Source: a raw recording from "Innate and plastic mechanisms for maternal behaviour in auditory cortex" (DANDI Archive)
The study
The authors image calcium in excitatory or inhibitory neurons of the auditory cortex of female mice while playing pure tones, recorded pup distress calls, or calls morphed in tempo. They ask how much of the cortex's sensitivity to pup calls is innate and how experience with pups and oxytocin shape it.

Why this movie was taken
It is one of many recordings, made to compare responses before co-housing with a mother and litter, at first retrieval and 24 h later. This C57BL/6 virgin female was co-housed and had just begun to retrieve pups. Prototypical calls (the most common interval between syllables) and non-prototypical calls were played; the session name suggests one of the first (j8a) and two of the second (j1a, j3a). Sound times are not stored. One grey panel: in vivo two-photon imaging of a calcium indicator (name not recorded) in inhibitory neurons; cells brighten as calcium rises with firing. Excerpt of raw frames 159-392 of 1220, 3.9 frames per s, 58.62 s. Five-frame running mean (1.3 s) and smoothing blur fast events; fine flickering grain is photon noise. Motion and bleaching are uncorrected, so image shifts can also change brightness. Fixed contrast; scale and orientation unknown.

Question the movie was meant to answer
Do inhibitory neurons in auditory cortex change their calcium signal during pup-call playback at this stage, and which ones?

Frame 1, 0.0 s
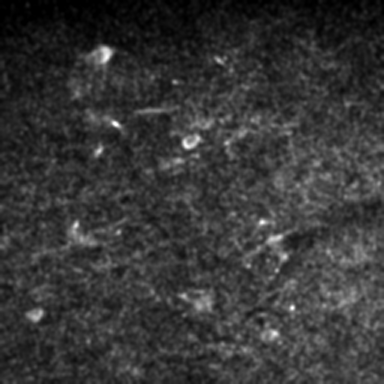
Sparse inhibitory neurons of the auditory cortex are carrying the calcium indicator here, set in a dim mesh of their own dendrites and axons. One small soma forms a bright ring around a dark centre, as expected when the indicator fills the cytoplasm but stays out of the nucleus. A few other somata look more filled, and short processes and bright spots are probably dendrites or axonal swellings crossing the focal plane. The dark, unlabelled band beside the elongated bright cell is probably a blood vessel.

In auditory cortex generally, sound-driven thalamic and local excitatory input makes these cells fire, voltage-gated channels admit calcium, and released GABA restrains and times the firing of neighbouring neurons. Other work suggests that pup experience and oxytocin adjust this inhibition so that it matches excitation to calls across a range of tempos. This female has just begun retrieving, so the recording asks which inhibitory cells calls of typical and atypical tempo engage.

The population looks mostly quiet, with a few distinct cells above a low, even neuropil. Yet one frame cannot separate firing from high expression or resting calcium, and calls may already have played. This frame is therefore only a reference for later changes.

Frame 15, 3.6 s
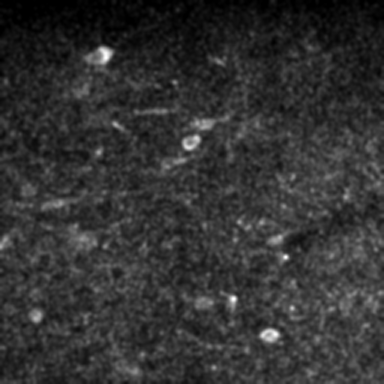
At least one inhibitory neuron probably begins firing late in this interval. A rounded soma well below the vessel stays moderately bright until about 3.1 s, then brightens sharply into a clear ring by 3.6 s, consistent with calcium entering the cytoplasm during a burst. A compact spot with a short process, beside a dimmer soma that lies between this cell and the multipolar neuron across the field, and a faint elongated profile on the far side appear at about the same time. Shared input, perhaps sound-driven, could recruit several cells together, but without sound times this cannot be tied to a call.

Earlier, the fine processes and one bright spot near the vessel fade by about 1.8 s, and the neuropil dims gradually. This could be calcium being pumped out after activity before the excerpt.

A small focal shift may also contribute, because some profiles change outline as well as brightness. The central ring-shaped neuron stays nearly steady, which argues against a uniform change in signal but cannot exclude local tissue movement.

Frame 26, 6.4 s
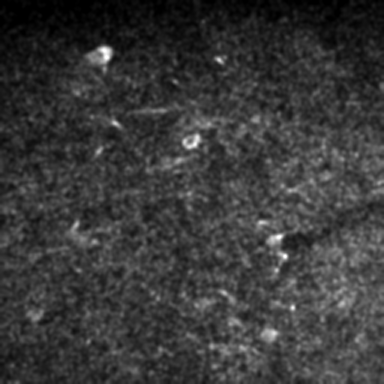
The rounded inhibitory soma well below the vessel probably completes a calcium transient: it brightens further to a peak near 4.6 s, then fades over about a second and a half, as expected when firing stops and pumps and exchangers clear calcium. Its dimmer neighbour shows no such rise. The dark nuclear centre is gone by 6.4 s, leaving a dim, even disc. The imaging plane may therefore have slid from mid-cell toward the cap, so the decline cannot be read as calcium alone.

Movement is now the better explanation for much else. The compact spot switches on by 3.6 s and off by 4.9 s, a span no longer than the averaging window, so a momentary displacement could produce it, while the rounded soma stays raised beyond that span. The elongated profile across the field also fades by about 5.6 s, and a thin process comes into view below the soma at the vessel's end. That soma then brightens through 6.4 s, from firing, refocusing or both. This weakens my earlier suggestion of shared recruitment at 3.6 s but not the rise in the rounded soma itself. The central ring-shaped neuron stays bright, with no clear response.

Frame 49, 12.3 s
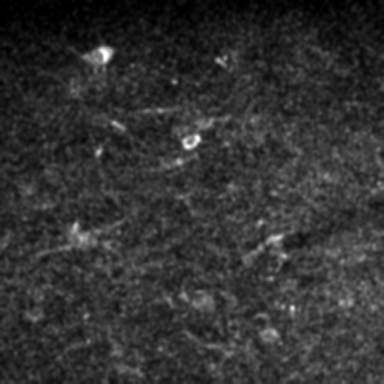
The fine inhibitory mesh brightens briefly as this interval opens, and the imaging plane then probably keeps drifting through the tissue, with one other candidate calcium rise. From about 6 to 7 s the mesh on both sides of the vessel and branching neurites below it strengthen together, then fade by 7.7 s. Synaptic calcium in many thin processes could do this, but so could a short visit to another depth.

From about 9 s, the neuron at the vessel's end shows a dendrite-like process leading away from the vessel, distinct by 11.3 s. Dendrites do not grow that far in seconds, and its soma, which dimmed until 8.4 s and then partly recovered, does not brighten in step, so refocusing fits better than firing.

The multipolar neuron across the field is the better somatic candidate: its soma and processes on both sides stand out together at 11.3-12.3 s. Spikes spreading back into the dendrites could do this, but so could a plane now cutting along the cell.

The rounded soma that peaked at 4.6 s stays dim, without a second transient, and regains a faint rim, supporting a shift in depth. The central ring-shaped neuron remains bright, with no clear response. Nothing here can be assigned to a call.

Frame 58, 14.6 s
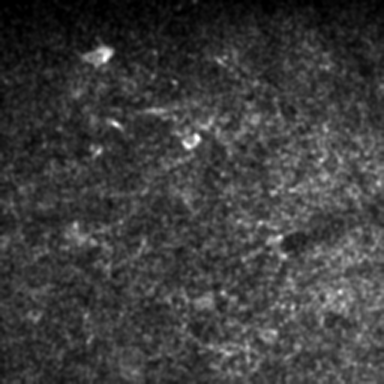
The fine dendrites and axons of the inhibitory network probably enter a shared calcium rise, while the distinct somata do not follow. The mesh changes little until about 13.3 s, then brightens from 13.8 s and is still rising at 14.6 s, most strongly on both sides of the vessel. The vessel and scattered small gaps, probably unlabelled cell bodies or capillaries, stay dark, so added background light is unlikely. Widespread synaptic input could raise calcium in many thin processes at once. A call, spontaneous activity or arousal could drive this, and the frames cannot say which.

Movement remains a serious alternative: the central neuron's ring opens on one side, suggesting another shift in depth, and a new plane might hold brighter neuropil. The brightening also resembles the one near 7 s, which could be the same neurites active again or the same depth revisited. The multipolar neuron loses its processes and dims, so its candidate transient is ending or it is leaving focus. The rounded soma that peaked at 4.6 s also dims, and the one at the vessel's end shows no clear rise.

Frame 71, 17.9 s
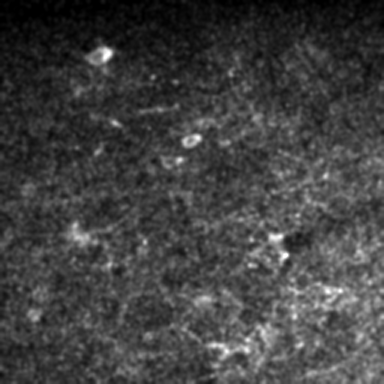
The shared rise in the inhibitory mesh probably ends here: fine processes around the vessel stay bright until 15.6 s, then dim by 16.4-16.9 s. A rise and fall over about three seconds fits a brief calcium load being pumped out after synaptic input or firing stops. Yet the multipolar neuron regains its soma and processes as the mesh fades, so a return toward an earlier depth could explain both changes.

From 17.4 s, a second, more local brightening follows. The profiles hugging the vessel's end and a branching process beyond the soma below it strengthen together by 17.9 s. This could be renewed dendritic calcium, but depth is clearly changing too: the central neuron's ring closes without brightening much, a new ring-like profile appears beside it, and rounded dark gaps, probably unlabelled cell bodies, sharpen in the mesh. Refocusing is therefore the safer reading, and no soma shows a convincing call response.

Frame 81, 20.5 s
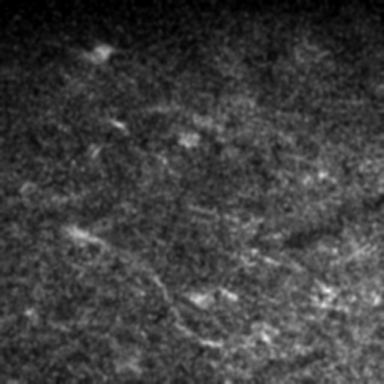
The inhibitory neuron below the vessel, the one between the multipolar neuron and the rounded soma active at 4.6 s, may become active here, but only for an instant. Its soma brightens abruptly at 18.7 s, while the central ring-shaped neuron and the profiles at the vessel's end still keep their outlines; it stays bright to 19.7 s and drops by 20.0 s. A short burst could load the soma with calcium, but this abrupt plateau lasts about as long as the averaging window. The underlying event therefore filled only one or two raw frames, about half a second at most, so a momentary shift in focus fits as well.

Tissue movement explains most of what follows. From 19.2 s the vessel-end profiles and branching process fade, the rounded soma is replaced by an outline with a bright spot, and the central neuron's ring shrinks, then fills in and dims, as if cut nearer its cap. The distant bright soma loses about a third of its brightness at the same time, so the whole field has changed depth. By 20.5 s the multipolar neuron shows a long process curving past the active soma. It reaches the site of the earlier branching process, which may therefore be part of the same cell. Refocusing, not growth or firing, best explains its appearance.

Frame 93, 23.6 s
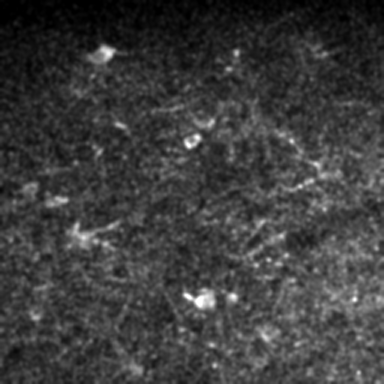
The inhibitory neuron below the vessel is the best candidate for renewed firing. Its soma stays dim until 22.0 s, brightens sharply by 22.5 s and remains bright at 23.6 s, while the compact spot beside it, already bright by 21.5 s, does not rise with it. Calcium entering during a burst and clearing slowly fits this, and it outlasts the brief event at 18.7 s. Yet the soma also becomes rounder and gains a short process, so a plane nearer mid-cell could add to the signal.

The tissue is clearly changing depth again. The central neuron's ring reopens from 21.5 s, and the multipolar neuron's long process fades as short branches come into view. By 23.0 s the profiles at the vessel's end are nearly lost, and beaded branches emerge beyond the vessel. Beading is common in inhibitory dendrites and in axons, so these are probably existing processes entering focus. The mesh shows no shared rise, and no response can be tied to a call.

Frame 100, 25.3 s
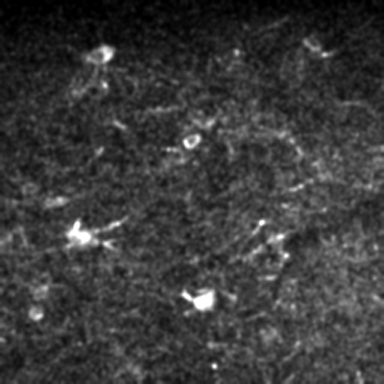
Two inhibitory neurons are probably loaded with calcium together. The soma below the vessel, already bright, strengthens further by 24.6 s and stays there. The multipolar neuron goes from a dim soma at 24.1 s to an intense one at 24.6-25.3 s. Its main processes were already in view and keep much the same layout, so firing explains the large somatic gain better than refocusing alone. Shared excitatory input could drive both cells, but the frames cannot tell a call from spontaneous activity.

A depth shift comes with the same step and may add to it: the compact spot beside the active soma shrinks to a faint process, the beaded branches beyond the vessel fade, and a ring-shaped soma sharpens near the far edge of the field. A small round soma beyond the multipolar neuron also brightens, for either reason.

The central ring-shaped neuron stays near its earlier brightness, which argues against a uniform signal gain. Both active somata look close to display saturation, so their plateaus do not show whether calcium is still rising.

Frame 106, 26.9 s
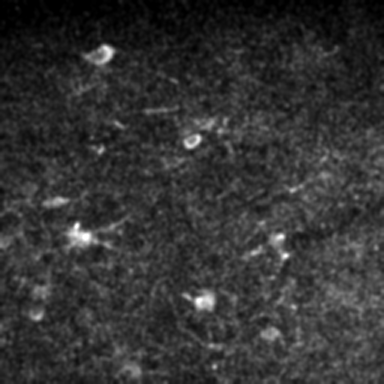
The two inhibitory neurons that were loaded with calcium are probably past their peak. The soma below the vessel drops out of near-saturation from about 26.1 s and is clearly dimmer and unevenly filled by 26.9 s. The multipolar neuron fades less, mainly in its processes. Falling together fits a shared drive ending, with pumps and exchangers clearing calcium at different rates in each cell. Their near-saturated plateaus could also hide when each decline began.

A depth shift accompanies the fall and may explain part of it. The bright spot and thin processes beside the vessel's end fade over the same second, while the profile at that end changes from a streak into a compact, soma-like body. The ring-shaped soma near the far edge is lost, and a small rounded soma beyond the active one gains a clearer outline. That gradual fade lasts about as long as the averaging window, so the plane may have moved abruptly. The central ring-shaped neuron stays steady, and no call response can be assigned.

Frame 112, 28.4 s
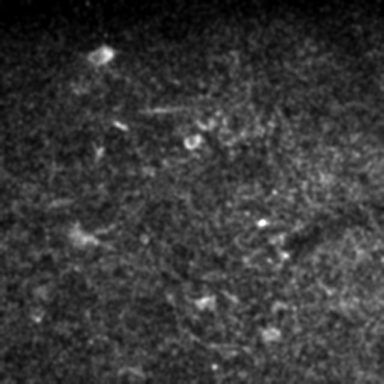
The two inhibitory neurons that had loaded together continue to lose calcium signal, but a new depth shift probably now explains much of the loss. The multipolar soma fades steadily and is dim by 27.9 s. The soma below the vessel also fades, then turns from a rounded body into an irregular wedge by 28.2-28.4 s, a change that calcium clearance alone would not produce.

Around the vessel, the mesh brightens from about 27.6 s while the lumen stays dark and the soma-like body at its end breaks up. A faint oblique process nearby becomes an intense compact spot over the same period. It may be a calcium-loaded swelling, but a dendrite or axon now cut crosswise would look the same.

The central neuron's ring opens on one side again by 28.4 s. Brighter mesh, dimmer somata and this open ring also coincided near 14.6 s, but the rest of the field does not otherwise match between the two times. They are therefore not clearly the same depth, and the resemblance does not settle whether the earlier mesh rise was calcium. No call response can be assigned.

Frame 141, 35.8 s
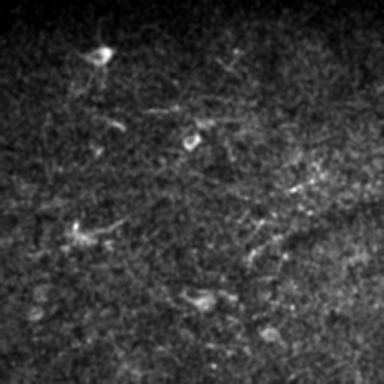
Most inhibitory neurons stay at low calcium signal, and the late brightening is probably a return to another depth. The pair that had loaded together at 24.6 s stays dim until about 33.3 s. By 35.8 s both are stronger, but the multipolar neuron gains mainly in one short branch and a long process, and the soma below the vessel in a patchy body with a side process. Renewed firing may add to this, but it lacks the earlier intense filling of the multipolar soma.

Beaded branches beyond the vessel emerge from 33.3 s, and thin processes appear at its end by 35.8 s. A distant bright soma also shows a clearer dark nucleus and fine processes, supporting refocusing across the field.

The soma-like body at the vessel's end re-forms at 29.7 s and fades by 32.3 s, while the neighbouring spot persists, so a local calcium rise is possible. The intense spot of 28.4 s fades by 29.7 s, and an oblique process later occupies its site, favouring a neurite cut crosswise. The central neuron's ring closes but shows no clear response.

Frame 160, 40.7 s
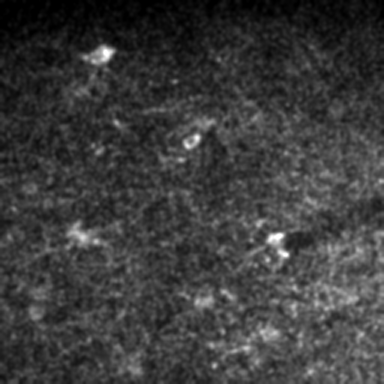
The inhibitory neuron below the vessel shows a very brief event that may be firing. Its soma is moderately bright through 38.4 s, jumps at 38.7 s, holds level to 39.7 s and falls in one step by 39.9 s. That plateau is no longer than the averaging window, so the underlying event filled about one raw frame, a quarter of a second. The sharp fall is the averaging window ending, and it shows no gradual calcium clearance. In its favour, the soma keeps much the same outline across the drop, and it is about twice as bright as when the surrounding field looked similar near 29.7 and 32.8 s. A momentary displacement remains possible.

The multipolar neuron does not rise with it: it brightens earlier, near 37.4 s, with its processes in view, and is dim again by 38.4 s. The rounded soma that was active at 4.6 s is raised from about 36.5 s, is strongest near 38.7 s and then fades, perhaps through shared input.

Depth is changing too: by 39.2 s the beaded branches beyond the vessel and the multipolar neuron's long process are largely lost. The soma-like body and adjoining spot at the vessel's end then intensify together to 40.7 s beside a still-sharp lumen, so a local calcium rise is plausible, though refocusing could do this.

The mesh below the vessel brightens late while the central ring stays closed, so this is not simply the depth seen at 28.4 s. No call response can be assigned.

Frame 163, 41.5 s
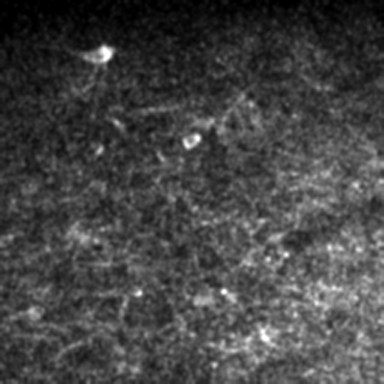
The imaging plane has probably moved again to a depth richer in fine inhibitory processes, and no soma shows a convincing new burst. The soma-like body at the vessel's end fades in under a second, leaving a faint streak and a few spots. That is fast for calcium clearance, especially after averaging, and it weakens my suggestion at 40.7 s of a local calcium rise there.

Over the same frames, the multipolar soma dims while thin, curving processes and a bright spot emerge beyond it. Fine branches also sharpen under the distant bright soma and near the central neuron. Existing dendrites and axons coming into focus explain this better than growth or firing.

The site of the rounded soma brightens by about a third as an irregular outline with an intense streak. Calcium could contribute, but the same site looked similar near 20 s, during the earlier large depth change. The mesh below the vessel brightens further, and synaptic input could add calcium there, but the field as a whole now resembles that of about 18-19 s, which favours a revisited depth. The soma below the vessel stays dim although the spot beside it sharpens, and the central ring keeps its brightness. No call response can be assigned.

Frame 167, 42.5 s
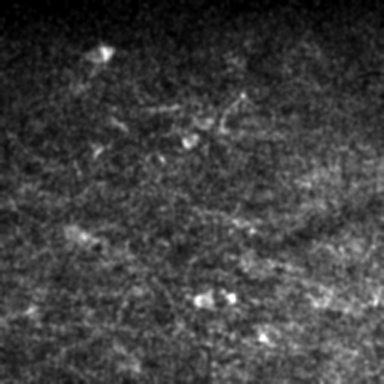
The inhibitory neuron below the vessel may be firing again, but the plane is also leaving the neurite-rich depth of 41.5 s. Its soma brightens steadily from 41.7 s to become a bright, irregular body by 42.5 s, as calcium entry during a burst could produce. The multipolar soma also recovers, but only modestly, so this is weak evidence for another shared drive like that at 24.6 s.

Other structures point to refocusing. Beside the active soma, the compact spot fades while the part adjoining it swells into a bright body. The curving processes and spot beyond the multipolar cell fade, and a curved neurite near the central neuron sharpens. That neuron's ring dims and partly fills in, as if cut nearer its cap.

The mesh dims while the vessel shows as a longer dark band. Fading mesh with brighter somata reverses the earlier pattern, which again favours depth over synaptic calcium. No call response can be assigned.

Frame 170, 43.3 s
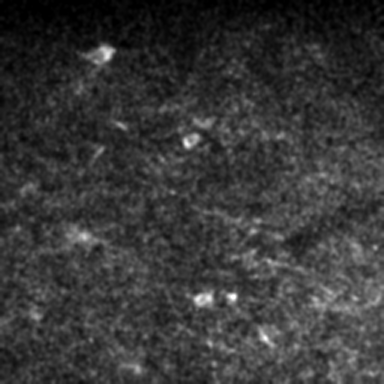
The inhibitory neuron below the vessel probably keeps its calcium load without adding to it. Its soma stays bright to 43.3 s, but its irregular body resolves into a rim around a slightly darker centre, as if the plane now cuts nearer mid-cell. This makes refocusing a larger part of the rise I linked to firing at 42.5 s.

Several cells support that depth change. The central neuron's ring closes again around a clear nucleus, the distant bright soma also regains a darker centre, and the curved neurite beside the central neuron is gone by 43.0 s. The compact spot beyond the active soma draws out into an oblique process, probably a neurite now cut lengthwise.

The mesh keeps dimming on both sides of the vessel. Synaptic calcium could be clearing there, but the simultaneous loss of whole neurites favours a new plane. The multipolar soma narrows without brightening, so the shared drive suggested at 42.5 s gains no support, and no call response can be assigned.

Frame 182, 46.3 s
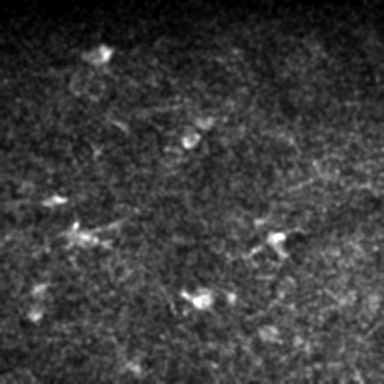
The inhibitory neuron at the vessel's end is probably beginning to load calcium while the imaging plane moves in steps into a level rich in somata and their main dendrites. Its soma appears at 43.8 s and strengthens through 46.3 s as its branches sharpen beside the dark lumen. By 46.3 s the surrounding field resembles that of 23.8-26.1 s, yet this soma is clearly brighter than it was then, so depth alone explains the rise poorly.

The plane is certainly moving too. The distant bright soma and the central ring-shaped neuron both dim to a low near 45.6-45.8 s and recover quickly, as they did around 20.5 s. The elongated profile across the field becomes bright by 45.3 s, and the multipolar neuron regains its branches by 45.8-46.3 s. The oblique process beyond the soma below the vessel gives way to a rounded soma, and faint ring-shaped somata appear below the distant bright cell, which refocusing explains best.

The soma below the vessel dips at 44.3-44.5 s, then brightens as a stout process with a bright tip appears on one side. Renewed calcium entry could add to this, but it was at least as bright at a similar depth near 24-26 s.

The elongated profile and a spot with a process also appeared together at 3.6 s, further weakening shared recruitment then. No call response can be assigned.

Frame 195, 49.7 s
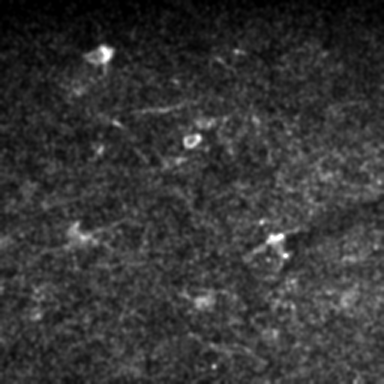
The inhibitory neuron at the vessel's end shows one of the clearest calcium transients so far. Its soma and three processes brighten together while keeping nearly the same layout and peak near 47.4 s close to display saturation. They lose about a quarter of that brightness by 48.9 s, then hold a raised level until 49.7 s. Spikes spreading back into the dendrites could load the whole cell this way, and the raised level could mean continued firing or slow clearance.

Refocusing explains less of it than the scene first suggests. Beaded branches beyond the vessel brighten and fade on a similar schedule, and the elongated profile across the field is lost by 47.4 s, so the plane is moving. But the field closely resembles that of about 24-26 s, when the same soma was only about half as bright. The neuron below the vessel and the multipolar neuron are, by contrast, dimmer than they were then, so the active cells differ between the two visits.

By 49.7 s the vessel-end soma has narrowed, the lumen shows as a longer dark band, and a thin neurite has emerged below the soma beneath the vessel. That soma and the multipolar neuron fade gradually, through calcium clearance, loss of focus or both. The central ring stays sharp without a clear transient, and no call response can be assigned.

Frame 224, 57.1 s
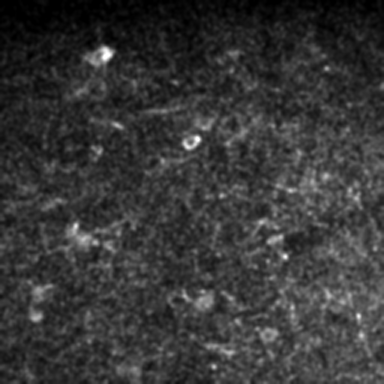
The inhibitory neuron below the vessel probably fires another brief burst. Its soma rises from about 50.4 s, peaks at 51.7 s at roughly twice its starting brightness and is dim again by 53.2 s, a faintly rimmed profile. The rounded soma beyond it rises by about half and the multipolar neuron by about a third, both peaking within half a second of it, which could reflect shared excitatory input. Unlike the events at 18.7 and 39 s, this rise and fall is graded. So fast a loss after averaging, with the mesh beyond the vessel brightening from about 53 s, suggests a depth shift cut the signal short or produced part of it.

The vessel-end neuron does not join them. It stays raised to about 51.2 s, then fades by 52.2 s to a narrow streak, while the bright spot on its lower process persists. Calcium clearing from the soma fits this, but the plane could also have left the soma and kept the spot.

Later changes look like refocusing: a small soma near the far edge shows as a ring at 54.5 s and a filled disc afterward, and a beaded neurite enters below the vessel by 57.1 s as the mesh strengthens. The central ring stays bright without a clear transient, and no call response can be assigned.

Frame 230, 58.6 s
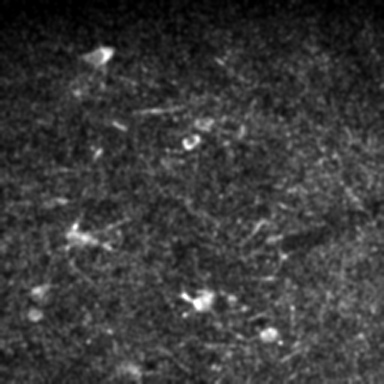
Two inhibitory neurons are probably taking up calcium together as the excerpt ends. The soma below the vessel and its stout side process brighten steadily, fastest from 57.6 s, while keeping much the same layout. The rounded soma beyond it follows, mainly from 58.1 s. Its dark nucleus fills in as it brightens, whereas a cut nearer the cap would more likely dim it, so firing is plausible. The multipolar neuron gains more modestly, and shared excitatory input could drive all three, as at 51.7 s.

Depth is shifting too, though less than in the large excursions: the beaded neurite and surrounding mesh fade, the lumen lengthens, and the multipolar cell's branches sharpen, while the field as a whole stays similar to that of 57.1 s. The vessel-end profile weakens, so recruitment is not uniform. The central ring thins on one side although the mesh is dimming, so ring shape alone does not identify a depth.

Both rises are unfinished, so their clearance cannot be checked, and no call response can be assigned.

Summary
Inhibitory neurons of the auditory cortex fire when excitatory input depolarises them. Calcium then enters, brightening the indicator until pumps and exchangers clear it, while released GABA restrains their neighbours. Here activity looked sparse and uneven between cells. A rounded soma well below the vessel was the first candidate, peaking at 4.6 s. Its neighbour, the neuron below the vessel, was then the most frequent one, with graded rises at 22.5-26, 51.7 and 57.6-58.6 s. Its abrupt events at 18.7 and 38.7-39.7 s each lasted only one or two raw frames, so they are weaker evidence. The multipolar neuron joined it most convincingly at 24.6 s and more modestly at 51.7 s and at the end, when the rounded soma also brightened. The vessel-end neuron brightened with its processes to a peak near 47.4 s and stayed raised until about 51 s. The central ring-shaped neuron showed no clear transient.

The imaging plane repeatedly moved, with two large excursions at about 17.5-23 and 41-46 s, when even the steadiest somata dimmed. This probably explains many changes, including much of the 42.5 s rise, and the mesh brightenings near 7, 15 and 28 s are not good evidence of shared synaptic calcium.

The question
The movie answers this only partly. Some inhibitory neurons probably change their calcium signal during the excerpt. The best evidence comes from two visits to nearly the same depth, at about 24-26 and 46.5-49 s. The vessel-end soma was nearly twice as bright at its peak on the second visit as on the first, while the neuron below the vessel and the multipolar neuron were brighter on the first. A change in opposite directions at a matched depth favours calcium. The rounded soma's rise at 4.6 s also clearly exceeds its brightness when the rest of the field looked similar. The central neuron gives no clear response.

Whether pup calls caused any rise is not answered: sound times are missing, and one recording cannot compare call types or experience stages. Depth shifts of several micrometres are known to change two-photon signals in awake mice (PMC7318612), and could hide or mimic responses here.

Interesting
1. The neuron below the vessel and the multipolar neuron sometimes rise together, at 24.6 and 51.7 s, but at 47.4 s the vessel-end neuron is the strongest cell instead. Shared input combined with cell-specific drive could explain this. Confidence is low to moderate; motion-corrected volumetric imaging with sound times and trial-by-trial correlations would test it.

2. The central neuron stays nearly steady, apart from dips as the plane moves. It could be silent, firing tonically, or express an indicator that reports its spikes poorly; in other work a single spike in a fast-spiking interneuron changed GCaMP6s by only about 1% (PMC10060165). I am fairly sure it shows no large transient, but not why. Targeted electrical recording during imaging, followed by staining for inhibitory subtypes, would distinguish these.

3. Similar depths seem to be revisited, as at 24-26 and 46.5-49 s, each time following a large excursion. Posture, movement or arousal could displace the brain and also alter inhibition, linking motion to real activity. Displacement is likely; a link to behavioural state is a guess. Recording pupil, movement and breathing alongside a calcium-insensitive structural marker would separate the two.

